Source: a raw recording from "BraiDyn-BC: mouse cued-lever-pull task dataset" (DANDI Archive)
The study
Water-restricted, head-fixed mice learned over 15 sessions to pull a lever with the right forelimb within 1 s of a tone and hold it for a water drop. The collection was made to relate cortex-wide activity to movement and to behavioural change during learning.

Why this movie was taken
It is one excerpt of many, not chosen for its content. Awake male VGluT1-Cre::Ai162 mouse VG1-GC#116, 116 days old, training day 11. GCaMP6s in excitatory neurons reports population calcium, not single cells, through intact skull. Olfactory bulbs at top, visual cortex at bottom, left hemisphere on the left. Left panel: blue-excited fluorescence, fixed contrast. Right panel: blue minus violet dF/F against each pixel's 25th percentile in the clip, black -3.4% to white +18.3%; some blood-flow signal remains on vessels. 199 frames, 0 to 59.4 s, about 0.3 s apart, each averaging 9 raw frames, so faster events are blurred. Scale not recorded. Tone at 3.8 s, followed by a successful pull; water at 4.2 s; licks 4.0-8.7 and 13.0-13.3 s. Lever-pull bouts recur throughout, the longest 4.2-9.7 s. Movement and lever sensors are not shown in the picture.

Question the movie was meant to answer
How, where and when does activity across the dorsal cortex vary around the tone, lever pulls, licking and water, and between them?

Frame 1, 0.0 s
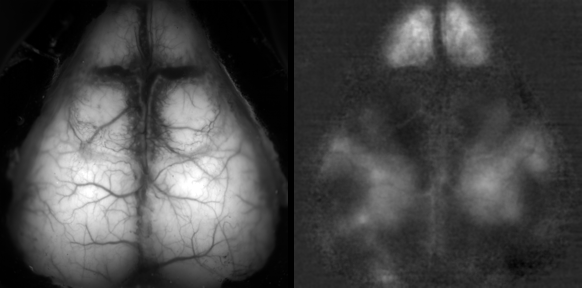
The dorsal cortex works as a set of linked maps, with frontal motor areas that plan and drive forelimb and tongue movement, somatosensory areas behind and lateral to them that receive touch and limb feedback, retrosplenial cortex along the midline and visual cortex at the back. The olfactory bulbs lie in front. Excitatory VGluT1 neurons carry GCaMP6s, whose fluorescence rises as spiking and synaptic input let calcium in and decays over roughly a second, so each region reports summed local activity, including neuropil. The tone, the right-forelimb pull and the water should recruit these maps in an order that the 0.3 s sampling can only partly resolve.

Now, 3.8 s before the tone, the cortex is already active while the mouse is pulling the lever uncued: a bout is recorded from 0 to 0.6 s. Both olfactory bulbs are about 9-10% above their own baseline, probably from sniffing-driven input. In both hemispheres calcium is raised in a patch that fits limb and trunk somatosensory cortex, with an arm running anterolaterally toward probable face and mouth cortex, while frontal motor, midline and most visual cortex stay near or below baseline. Limb and trunk feedback from the pull is a likely source. The two hemispheres average the same, which argues against a purely right-forelimb signal, so the whole body probably moves with the pull.

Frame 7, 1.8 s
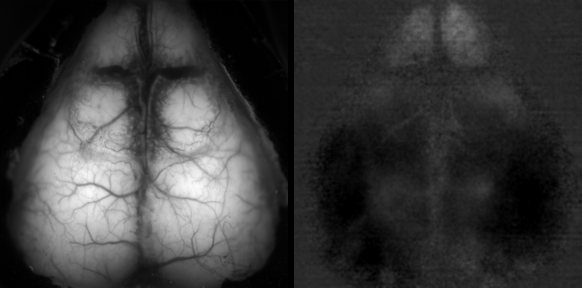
The cortex falls out of its active state into a quiet one about 2 s before the tone, after the pull bout ends at 0.6 s. The limb and trunk somatosensory patches hold until about 0.9 s, and a small focus in the right hemisphere lasts longest. Meanwhile a strip behind left barrel cortex, probably posterior parietal or lateral higher visual cortex, strengthens to a peak near 0.9 s without an equal partner on the right, so the hemispheres are not simply rising and falling together.

Both bulbs then lose most of their signal between 1.2 and 1.5 s as the somatosensory patches fade, and lateral cortex sinks below its own baseline by 1.8 s. The shared timing suggests a brain-wide change, perhaps as the movement and sniffing around the pull die away; the load sensor reads low from 2 s. The bulbs lose 60-70% within 0.3 s, faster than the 0.36-0.65 s half-decay of GCaMP6s in transgenic mice (PMC4177405). The drop is present in the blue-excited fluorescence itself, so an error in the blood-flow correction does not explain it, and its source is unclear. Right anterolateral frontal cortex is faintly raised at 1.8 s, too weakly to call preparation.

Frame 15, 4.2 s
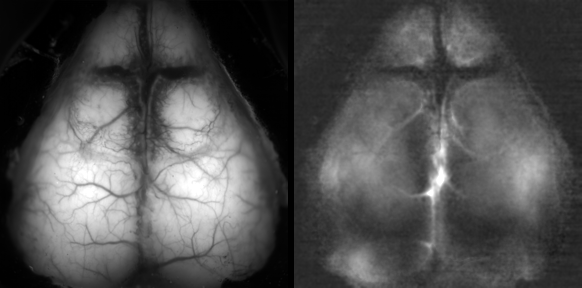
Excitatory cortex leaves its quiet state before the tone, then becomes broadly active around the pull. Calcium rises in both frontal motor areas by 2.7 s and draws into smaller posteromedial foci by 3.3 s, while the load sensor records little body movement. That could be preparation, and one trial cannot settle it. Left posterolateral visual cortex is already active by 2.7 s while the right is below its baseline, joining only by 3.3 s. Right barrel cortex also rises by 3.3 s, before the 3.8 s tone, so it is not tone-evoked. Whisking or whisker contact is a plausible cause.

Between 3.9 and 4.2 s, as licking starts and the pull bout begins, activity spreads through lateral frontal and somatosensory cortex of both hemispheres. Left limb and face cortex catches up, which fits right-forelimb drive and feedback plus licking. Both bulbs also recover. Water has only just arrived, so it cannot explain the earlier rise. The abrupt midline signal follows the sagittal sinus and its veins. Blue-excited fluorescence there jumps by about 25%, and subtraction still leaves 16%, so it is probably blood-volume change or a vertical shift of the brain (lateral drift is negligible), not retrosplenial firing.

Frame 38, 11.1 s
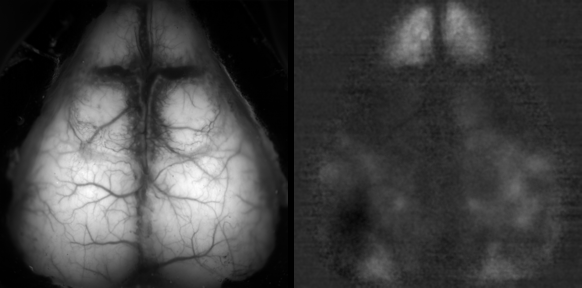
Excitatory cortex reaches its strongest task response just after water, then settles into a sustained licking-and-pulling pattern. At 4.5-4.8 s probable mouth cortex rises about 13% in both hemispheres, with limb somatosensory and anterolateral frontal cortex near 10%. From 5.4 to 8.7 s, calcium stays raised in these areas, fitting tongue and jaw drive plus touch and limb feedback. The probable forelimb focus is bilateral at first but persists more clearly on the left from about 7 s, as expected for right-forelimb pulling. Barrel cortex falls low, perhaps because whisker input drops.

From 9.3 s, after the last lick at 8.7 s but with the pull bout still running to 9.7 s, limb somatosensory, barrel, posterior parietal and right visual cortex rise again and peak at 9.6-9.9 s, while frontal and mouth areas weaken slightly. The bulbs rise with them. Feedback from the end of the pull, posture change or whisking could cause this; the end of pulling cannot have triggered it. By 11.1 s most cortex is quiet, yet the bulbs remain raised, so they need not follow cortical state. The midline signal fades and several vessels turn dark, supporting its vascular or motion origin.

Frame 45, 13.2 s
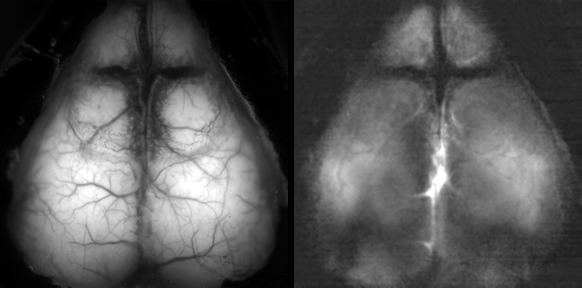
Whisker cortex leads this second activation, and the wider cortex joins as a new pull and brief licking begin at 13.0 s. From 11.4 s, excitatory activity builds over barrel cortex in both hemispheres, most compactly on the left, reaching about 8% by 12.6 s. Weaker signal extends toward medial frontal cortex, more clearly on the right, which fits whisker sensorimotor circuits engaged by whisking or whisker contact, though neither is shown. Right visual cortex is active only transiently, near 12.0-12.3 s, and the bulbs weaken meanwhile, so this is not a general arousal rise. Cortex just behind barrel cortex stays below baseline, on both sides by 12.6 s; that could be reduced firing or leftover blood-flow signal.

At 12.9-13.2 s, frontal and lateral somatosensory cortex rises broadly, with partial bulb recovery. The pull bout from 13.0 s and licks at 13.0-13.3 s fit forelimb and mouth recruitment, but the sinus, its veins and the skull edge brighten within the same step. Brain motion or blood-volume change therefore probably inflates the rise, and this midline signal again accompanies the start of a pull.

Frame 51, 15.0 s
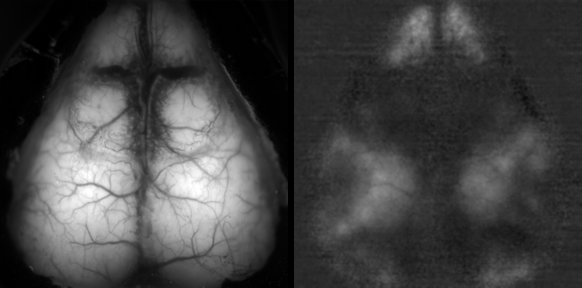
Excitatory activity shifts from whisker and frontal cortex into limb and trunk somatosensory cortex as the brief licking ends and lever pulling continues to 14.5 s. At 13.5 s, just after the last lick, probable forelimb foci stand out while barrel cortex weakens. The hindlimb and trunk territory next to them, recruited with the broad rise, holds at 6-7% through 14.4 s as frontal cortex falls toward baseline, and then fades once the pull bout is over. Sustained feedback from pulling and the posture that supports it is the likely cause.

By 14.4-15.0 s, left barrel cortex is low inside an active rim that includes the posterior parietal or lateral visual strip; the right strip is much weaker. This map resembles the one at 0-0.9 s, which also accompanied and followed a pull, so it needs no tone or water. The bulbs stay high from 13.8 to 14.7 s, then decline as the somatosensory patches weaken. The sinus signal mostly vanishes between 13.5 and 13.8 s, too fast for GCaMP6s decay, supporting a motion or blood-volume origin.

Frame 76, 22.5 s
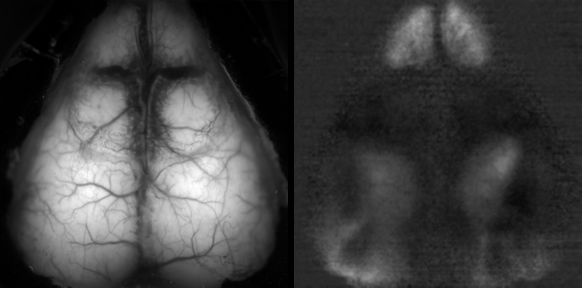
Excitatory cortex runs two further cycles around lever pulls, with no new tone, water or licking. After a near-quiet state at 16.2 s, right visual cortex flashes by about 17% within one 0.3 s step at 16.5 s, with a weaker left partner, while right limb cortex is below baseline. Visual input or spontaneous activity could cause it. A pull bout follows at 17.1-17.7 s: the sinus brightens sharply at 17.1 s, and frontal and somatosensory areas and the bulbs rise in both hemispheres. By 18.6 s frontal cortex has faded while posterior parietal and visual areas strengthen.

Visual cortex then peaks on both sides at 19.2-19.8 s, near 13%, and is still bright at 20.1 s as somatosensory cortex and parts of the bulbs drop below baseline, so visual populations can be active without the somatosensory map and between pulls.

At 21.3-21.6 s the sinus and its veins stand out as the next pull starts (21.4-21.8 s), again with movement. The limb-trunk map and strong bulbs follow, peaking at 21.9-22.2 s, strongest anterolaterally on the right. They are fading by 22.5 s, leaving a left visual rim around a dim centre.

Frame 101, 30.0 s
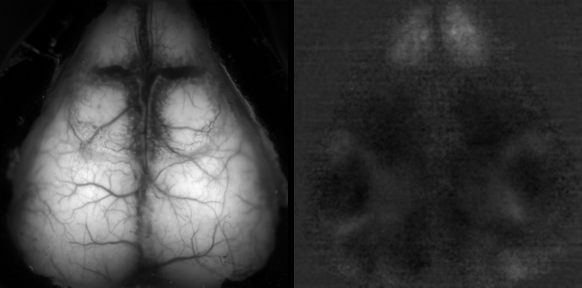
Excitatory cortex keeps switching between maps with no tone, water or licking, now mostly in step with short lever pulls. A single pull at 22.9 s brings no broad rise; the somatosensory patches and most bulb signal fade instead. Barrel cortex rises on both sides from 24.3 to 24.9 s, joined by a band reaching medial frontal cortex, the whisker sensorimotor pattern of 12.6 s, and again the bulbs sit low, here below baseline. As then, this pattern comes just before a pull (25.1-25.4 s), after which forelimb cortex and the bulbs rise briefly.

Right visual cortex stays active through most of 23.7 to 26.4 s while left visual cortex falls below baseline by 24.9 s. A uniform arousal change cannot explain that; lateralised visual input or spontaneous activity could. Limb somatosensory cortex at 26.4 s also favours the right, opposite to a right-forelimb signal.

A longer pull bout runs from 28.1 to 29.8 s. The sinus brightens at its start, and by 28.8 s somatosensory cortex is broadly active on both sides with strong bulbs and little frontal signal, which fits body feedback during pulling. By 30.0 s it is quiet, with low barrel cortex inside faint rims.

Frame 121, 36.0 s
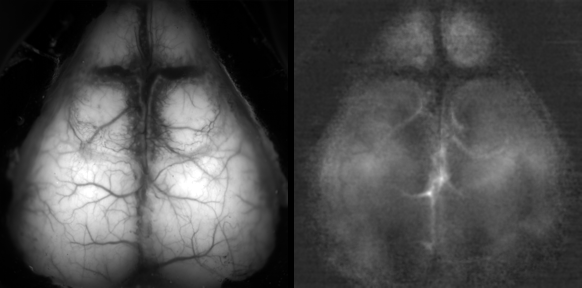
Excitatory cortex runs two similar cycles without a tone, water or licking, each ending in a lever pull: visual cortex active in a quiet map, then broad recruitment. At 30.9 s visual foci stand out in both hemispheres as the bulbs fall to or below baseline; from 31.5 s barrel and lateral somatosensory cortex join, more strongly on the left, and a pull bout runs from 31.9 to 33.2 s. At 35.1 s the visual foci return with low bulbs, plus faint medial frontal and retrosplenial bands, before frontal and somatosensory cortex and the bulbs rise by 36.0 s, as pulling starts again at 35.9 s. The pulls are the likely drive for both broad rises; visual activity coming first in two cycles does not show that it triggers them.

Between them, at 33.0 s, strong bulbs again accompany active rims around low barrel cortex late in the pull bout. The bulbs stay raised at 33.9 s while frontal and somatosensory cortex sinks and right posterolateral cortex stays active, so the pairing is loose.

The sinus and veins brighten weakly at 31.8-32.1 s, darken at 33.0 s and brighten strongly at 36.0 s, so motion or blood volume at pull onset probably inflates the latest rise.

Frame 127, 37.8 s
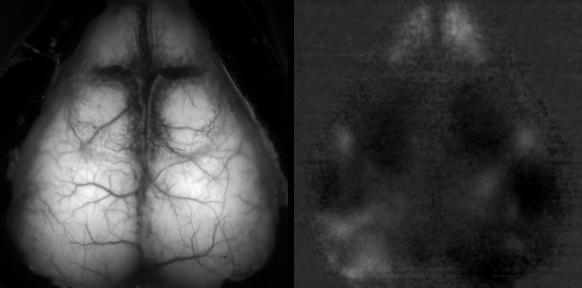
Excitatory cortex repeats the sequence seen around the 13 s pull, now without licking: broad recruitment, then the limb and trunk somatosensory map, then quiet, during and after a pull bout at 35.9-37.0 s. As the sinus signal vanishes by 36.3 s, again too fast for GCaMP6s decay, limb-trunk cortex brightens, most on the right. That bias does not fit a right-forelimb pull alone; a posture adjustment involving the left body is a possible cause.

Frontal cortex fades by 36.6-36.9 s and barrel cortex sinks inside its active rim while the bulbs are strong. The limb-trunk patches start to decline as the bout ends, then the right one loses about three quarters of its signal between 37.2 and 37.5 s. That step is too fast for calcium decay alone, so a delayed blood-flow change probably adds to the end of input. The left posterior parietal or lateral visual strip instead peaks near 37.2-37.5 s, and left visual cortex behind it rises as the strip dims at 37.8 s, so posterior activity is partly independent.

Small probable mouth foci persist on both sides. Frontal and right barrel cortex fall below baseline, from reduced firing or imperfectly corrected, delayed blood flow.

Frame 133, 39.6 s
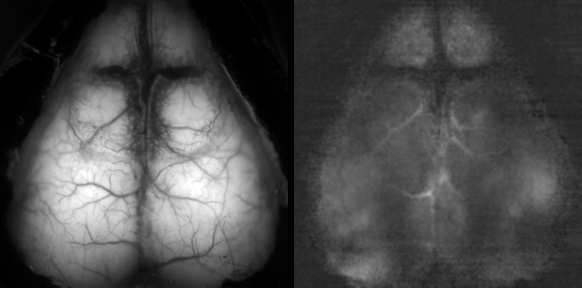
Excitatory cortex leaves a quiet state through a medial network, then whisker cortex joins, and a lever pull follows at 39.7 s. While most cortex and the bulbs are at or below baseline at 38.1-38.4 s, left visual cortex alone stays active, again without a matching right focus. At 38.7 s paired bands appear in probable retrosplenial cortex, sharpest on the right, continuing forward into medial frontal cortex. They flank a darker sinus, so unlike the earlier midline signal they probably report local firing. Retrosplenial cortex is a prominent node of the rodent default-mode network, which salient stimuli suppress (PMC9931216); recruitment here, with little body movement on the load sensor, could reflect such a resting state or the approach of the pull.

Barrel cortex, weakly active on the left at 38.7 s, strengthens on both sides by 39.3 s while limb-trunk cortex stays low. This repeats the whisker map with low bulbs just before a pull, and whisking remains a guess.

By 39.6 s the bulbs, sinus and veins brighten abruptly with the whole cortex as pulling starts, so motion or blood volume probably inflates this rise. The bulbs' loss within 0.3 s after 37.8 s is also too fast for GCaMP6s decay alone, weakening their use as a sniffing readout.

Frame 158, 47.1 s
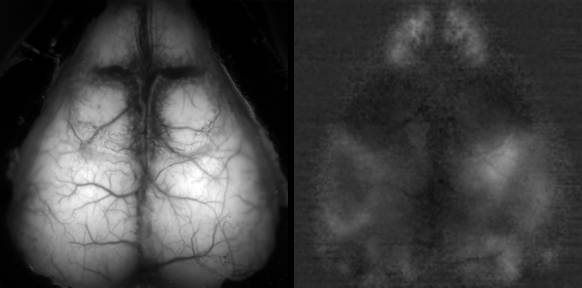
Excitatory cortex moves repeatedly from its whisker map to its limb-trunk map around uncued lever pulls, with no tone, water or licking. During and just after the pull at 39.7-40.4 s the sinus signal goes and the limb-trunk map with strong bulbs replaces the broad rise, as after 13 s and 36 s. This time it clearly favours the left: the probable left forelimb focus reaches about 11% at 40.2-40.5 s against 6% on the right, as expected for a right-forelimb pull. The left posterior parietal or lateral visual strip is as strong and outlasts it, although it is not primary limb cortex.

After quiet at 42.0 s, barrel cortex rises on both sides by 43.2 s, just as a brief pull begins at 43.3 s. At 44.7 s posterolateral visual areas are active bilaterally while left limb cortex falls well below baseline, through reduced firing or uncorrected blood flow. Barrel and medial frontal cortex are co-active by 45.9 s without sinus brightening, making neural recruitment more likely; the bulbs are very low. Pulling starts at 46.2 s with a small sinus rise, and the limb-trunk map and bulbs return, peaking near 46.8 s at a right probable forelimb focus, opposite to the previous pull. The two maps are better read as successive phases around a pull than as opposed states.

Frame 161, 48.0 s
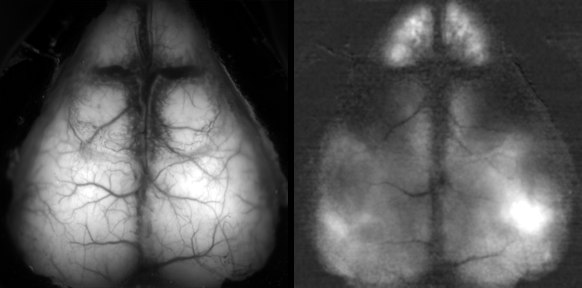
Excitatory cortex moves from a limb-dominated map to a strong posterolateral activation, centred in the right hemisphere, inside a pull bout that began at 46.2 s. The right probable forelimb focus weakens by about a quarter at 47.4 s. By 47.7 s a new focus ignites behind and lateral to it, near the border of barrel cortex and lateral higher visual cortex, and by 48.0 s it reaches the display ceiling, so its true peak is unknown. It brightens in place where signal was faint, which fits new local recruitment better than a wave from the forelimb focus. It starts about 1.5 s into the bout, so pull onset did not trigger it. The matching left strip rises too, but less. Left whisker contact or lateralised visual input could cause the bias; neither is shown.

Retrosplenial, medial frontal and visual cortex rise more modestly alongside, while anterolateral frontal cortex stays low. The sinus and veins remain dark, so the motion or blood-volume signal of earlier broad rises is less likely to dominate here. The bulbs nearly vanish at 47.4 s, then return strongly, a loss again too fast for GCaMP6s decay alone.

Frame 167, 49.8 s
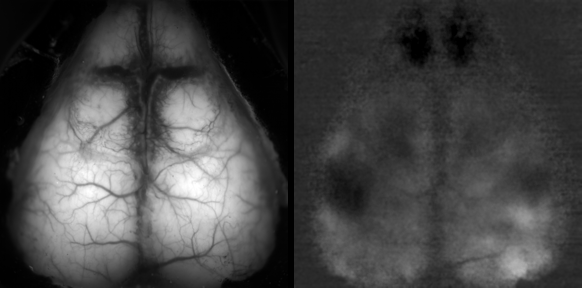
The right posterolateral population reaches its peak and then loses its drive as the pull bout ends at 48.5 s. The focus stays at the display ceiling to 48.9 s and is widest at 48.3-48.6 s, extending anteromedially toward limb-trunk cortex, then shrinks back to its starting core, down to about 6% by 49.8 s. Spread through local connections could explain the extension, but so could a graded rise in already active tissue. The fade over about 1.2 s fits calcium decay after spiking subsides. The left strip, which lagged by about 0.3 s, nearly matches it at 48.6 s and fades alongside, so drive reaching the left later, perhaps through callosal coupling, or a shared but uneven input could link the two. The load sensor records raised body movement from 48 to 50 s, a possible source of that input.

Right posterior visual cortex holds near 11-12% as the focus fades, leaving a separate focus by 49.8 s, so visual populations again outlast the broader map. Left barrel cortex falls below baseline from 49.2 s and the right dims by 49.8 s, through less firing or delayed blood flow.

The bulbs stay raised to 48.9 s, then drop below baseline by 49.2-49.5 s, again too fast for GCaMP6s decay alone.

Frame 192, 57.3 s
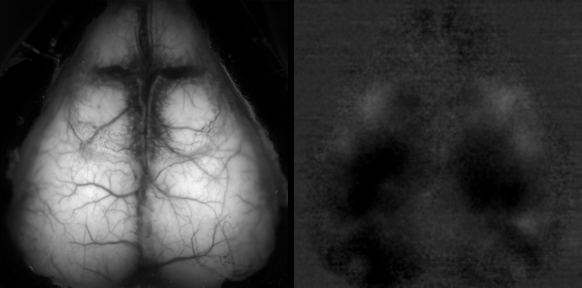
Excitatory cortex passes through several maps around three short lever pulls and ends with frontal and somatosensory areas opposed, still without a tone, water or licking. A pull at 50.8-51.3 s comes with a broad rise, most at a left probable forelimb focus, which fits right-forelimb use. The sinus and veins brighten from 50.7 s too, so motion or blood volume probably inflates the rise. The bulbs sit at the display floor until then, so their true depth is unknown.

By 52.2 s little remains except the posterolateral strips. Another pull at 52.7-53.1 s brings a sharp sinus flash at 52.8 s, and by 53.4 s the strips are strong on both sides, joined by limb-trunk cortex and strong bulbs around low barrel cortex, so the recurring map can be nearly symmetric.

Both frontal motor areas are then weakly active from 54.6 to 55.5 s, without matching somatosensory activity and with the load sensor almost still. A pull follows at 55.8-56.0 s, so this may be preparation. Somatosensory cortex follows at 56.1 s, more strongly on the right, and by 57.3 s much of that territory is far below baseline on both sides. Reduced firing or delayed blood flow after activation could explain this trough. Anterolateral frontal cortex is now weakly raised without licking, so its activity is not specific to licking.

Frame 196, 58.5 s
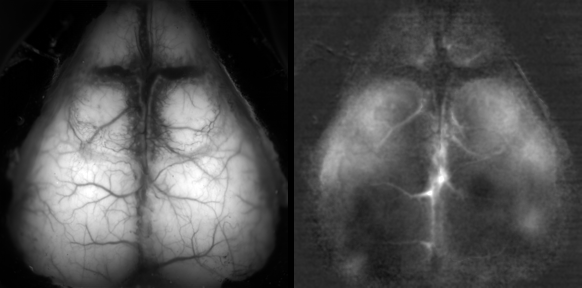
Anterolateral frontal cortex builds activity on both sides while limb-trunk somatosensory cortex stays suppressed, and then the wider cortex joins as a lever pull begins at 58.4 s. Frontal calcium climbs from about 2.5% at 57.3 s to 5.5% at 57.9 s and nearly 10% at 58.2 s, starting before the sinus brightens at 58.2 s, so the early rise is probably neural. In other mice this region drives tongue and mouth movement and partly overlaps the rostral forelimb area (PMC10255067), and widefield activity can predict self-initiated lever pulls seconds ahead (PMC9671502). No licks are recorded here, so preparation of the pull is the best guess.

The somatosensory troughs meanwhile become compact and nearly symmetric, at the display floor by 57.6-57.9 s, so their true depth is unknown. Shared inhibition or withdrawn input could produce this, as could delayed blood flow.

At 58.2 s activity extends into probable mouth and face cortex, and the right posterolateral focus strengthens. By 58.5 s the troughs have largely filled as the sinus, veins and skull edge brighten sharply and the bulbs recover slightly. Motion or blood volume therefore probably inflates this last step, so the filling cannot be read simply as renewed somatosensory firing.

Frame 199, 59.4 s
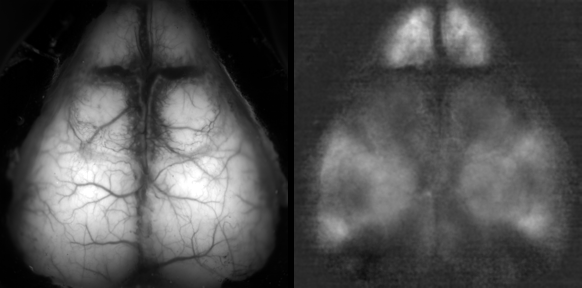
Excitatory cortex hands activity from frontal to limb and trunk somatosensory areas during a lever pull at 58.4-59.2 s, ending in the same map as at the start, with no tone, water or licking. As after the 13, 36 and 39.6 s rises, the sinus signal largely vanishes within 0.3 s. Limb-trunk cortex nevertheless keeps gaining calcium on both sides, from about 3.5% at 58.8 s to 7% at 59.4 s, so renewed firing now looks likelier than at 58.5 s, although recovery from a delayed blood-flow dip could still contribute. Anterolateral frontal cortex fades progressively, fitting an action followed by body feedback.

The posterolateral strips strengthen almost symmetrically and left barrel cortex stays low inside its active rim, while left posterior visual cortex loses its focus. Both bulbs return by 58.8 s and keep climbing, again pairing with this map. The order resembles that seen around earlier pulls, so it looks like a common sequence around pulling, with its supporting posture, and not a reward-specific response.

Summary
Excitatory neurons of the dorsal cortex work as linked motor, somatosensory, whisker and visual maps. Over this minute they ran through a recurring sequence around lever pulls, nearly all of them uncued. Before a pull, limb-trunk somatosensory cortex and the bulbs were usually low, while visual or barrel and medial frontal cortex could be active (12.6, 25, 39 and 46 s). At pull onset the cortex rose broadly as the sagittal sinus brightened. Limb-trunk cortex and the bulbs then peaked within about a second (14, 22, 29, 36.6, 40.5, 53.4 and 59 s). Visual areas were often active between pulls, as in a right flash at 16.5 s and a bilateral peak at 19.2-19.8 s.

Around the cued pull (3.9-4.8 s), frontal, mouth and limb cortex gave a strong, broad rise, then sustained activity until 8.7 s, fitting licking and pulling. A right posterolateral focus reached the display ceiling at 48.0-48.9 s, late in a pull bout, and fell to about 6% by 49.8 s.

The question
This movie answers partly. Limb-trunk cortex averaged near 0% above baseline 0.6-0.9 s before the 16 pull-bout onsets that fall within the clip and about 4% 0.6-0.9 s after; the bulbs went from about 0 to 5%. Forelimb cortex rose on both sides with no consistent left bias, so these signals are not simply right-forelimb ones. Added to this, the cued trial recruited mouth and anterolateral frontal cortex strongly and for longer, and the brief licks at 13.0-13.3 s did so for about a second.

It cannot separate tone, pull, licking and water, which fall within about 0.4 s in a single trial. Frontal and right barrel cortex rose before the tone, and water arrived after the broad rise began. The sinus brightened at 15 of the 16 onsets, so blood volume or vertical brain motion probably inflates the rises at pull onset.

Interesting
1. Limb-trunk activity follows pull onset with or without tone, water or licking, and two other sessions of this mouse show the same order. It could be body feedback, since it is bilateral. I am confident of the order and unsure of the cause. Compare with body video, and block limb feedback.

2. Barrel activity tends to peak first, limb-trunk cortex next and the bulbs last, as phases of one sequence and not as opposed states: barrel and limb-trunk signals rise and fall together overall (r about 0.6). Whisking and sniffing around pulls could explain it. Some bulb drops outpace GCaMP6s decay although they are present in the blue-excited signal itself. Record respiration and whiskers, with a calcium-insensitive fluorophore as control.

3. The right posterolateral focus ignites locally at 47.7 s, and a left partner follows about 0.3 s later, nearly as strong by 48.6 s. Left whisker contact, visual input or spontaneous coupling could explain it. The event is clear, but its area and cause are uncertain. Map the area with whisker and visual stimuli, film the face, trim left whiskers, and repeat in darkness.

